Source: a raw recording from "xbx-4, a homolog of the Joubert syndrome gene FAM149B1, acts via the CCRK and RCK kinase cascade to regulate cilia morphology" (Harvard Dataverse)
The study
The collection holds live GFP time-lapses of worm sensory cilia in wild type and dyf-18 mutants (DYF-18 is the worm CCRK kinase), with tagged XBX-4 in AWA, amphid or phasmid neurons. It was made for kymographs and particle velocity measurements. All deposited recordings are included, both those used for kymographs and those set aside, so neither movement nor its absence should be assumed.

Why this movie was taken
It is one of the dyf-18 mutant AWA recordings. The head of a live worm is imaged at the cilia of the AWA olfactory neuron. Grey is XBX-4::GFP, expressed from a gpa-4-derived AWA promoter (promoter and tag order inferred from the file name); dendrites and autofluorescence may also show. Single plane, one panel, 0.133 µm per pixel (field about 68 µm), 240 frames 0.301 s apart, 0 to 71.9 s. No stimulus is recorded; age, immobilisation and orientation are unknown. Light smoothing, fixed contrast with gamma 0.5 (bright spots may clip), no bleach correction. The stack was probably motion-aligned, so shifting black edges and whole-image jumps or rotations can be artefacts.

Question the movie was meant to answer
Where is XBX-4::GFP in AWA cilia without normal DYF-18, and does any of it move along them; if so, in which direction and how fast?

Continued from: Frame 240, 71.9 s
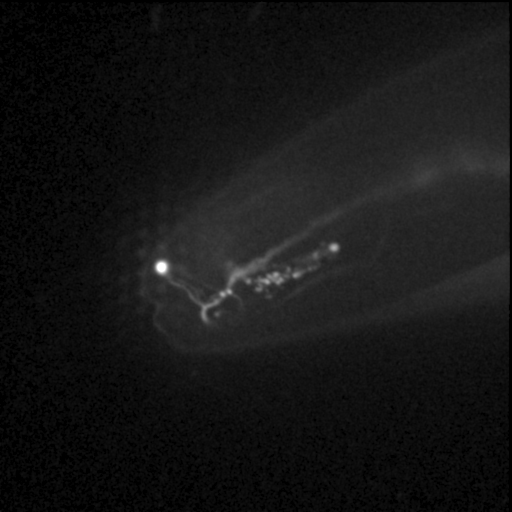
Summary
The AWA neuron builds its olfactory cilium at the nose, and IFT motors normally carry material along it. In this dyf-18 worm, XBX-4 fills the dendrite faintly and extends into a cilium with one short curved process and one thin process reaching an intense body at the nose, probably a swollen tip. From 0 to 71.9 s, XBX-4 keeps this distribution. Two puncta near the presumed base stay about 1 µm apart, the nearer about 3 µm from the fork, probably as retained pools; balanced exchange would look the same.

The head, meanwhile, flexes weakly. Clear turns occur at about 4–7.5, 8.7–9.9, 11.7–13.5, 28.3–32.2 and 56.9–58.1 s, and larger reversals at 61–69.8 s, probably from head muscle activity with some alignment error. Probable backward slides occur after 3.5 s, near 25–26 and after 47 s. The ending also drifts out of focus: cilium, puncta and the large spot outside the cilium fade together, the puncta and spot to about half by 30 s, recover to about nine-tenths by 34 s, and fade again after 45 s. The recovery shows that most of the first fading was defocus, so neither XBX-4 loss nor ciliary growth or shortening is supported.

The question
The movie answers the question partly. Location is fairly clear: without normal DYF-18, XBX-4 still enters the AWA cilium, with bright pools near the presumed base and probably at the tip (0.0, 34 and 71.9 s). The base and tip are inferred from shape alone.

No movement along the cilium is found. Over the whole 72 s the paired puncta stay within about 0.1 µm of their place relative to the fork. With head motion removed, neither the base segment nor the long process shows a moving particle in either direction; one carrying about a quarter of the long process's own signal at 0.7 to 1 µm/s would have stood out. Dimmer, slower or very frequent trains could still be hidden, and the faintest strands are too dim for this test to be as strict, so absence of transport is not shown and no speed is assigned.

This stillness is not a necessary result of losing DYF-18. In two other dyf-18 recordings of this collection, XBX-4 trains run along AWA processes at roughly 0.7 to 1 µm/s, mostly one way; in one of them, mainly away from the presumed base with fainter returning tracks. Why this cilium looks still is unknown: few trains, a stalled cilium, or injury from imaging are all possible. One worm cannot assign the difference to the mutation.

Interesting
The nose body may be a ciliary tip swollen with XBX-4, as when return transport fails: in mammalian cells, losing the CCRK-target kinase ICK overfills bulged tips with IFT proteins [PMC8500422]. Another dyf-18 recording has a similarly intense body on its AWA cilium, and the two wild-type recordings viewed do not. Confidence is moderate that it belongs to the long process, and low on cause. Unclipped z-stacks with membrane and IFT markers would test this; photobleaching would show whether XBX-4 there exchanges.

The puncta beside the dendrite keep their arrangement, nearly all within 0.1 µm, and end in a large spot (0.0 to 71.9 s). They could be AWA vesicles taken up by the amphid sheath glia, as shown for a tetraspanin cargo [PMC8492061], another process, or autofluorescence. Puncta or short streaks also lie beside AWA dendrites in wild type here, so such material need not reflect the mutation. I am confident they are held in place, but unsure what they are. Glial and lysosomal markers, plus worms lacking GFP, would separate these.

A thin arc leaves the cilium near the paired puncta throughout, a second strand runs toward the nose, and a third curves rearward below the puncta beside the dendrite. Some branching may persist without DYF-18; the arc could also be a periciliary branch [PMC11593760], and the strands the partner AWA or a cilium turned rearward, as one other dyf-18 recording appears to show. Confidence is low to moderate; three-dimensional imaging with single-cell labelling would decide.

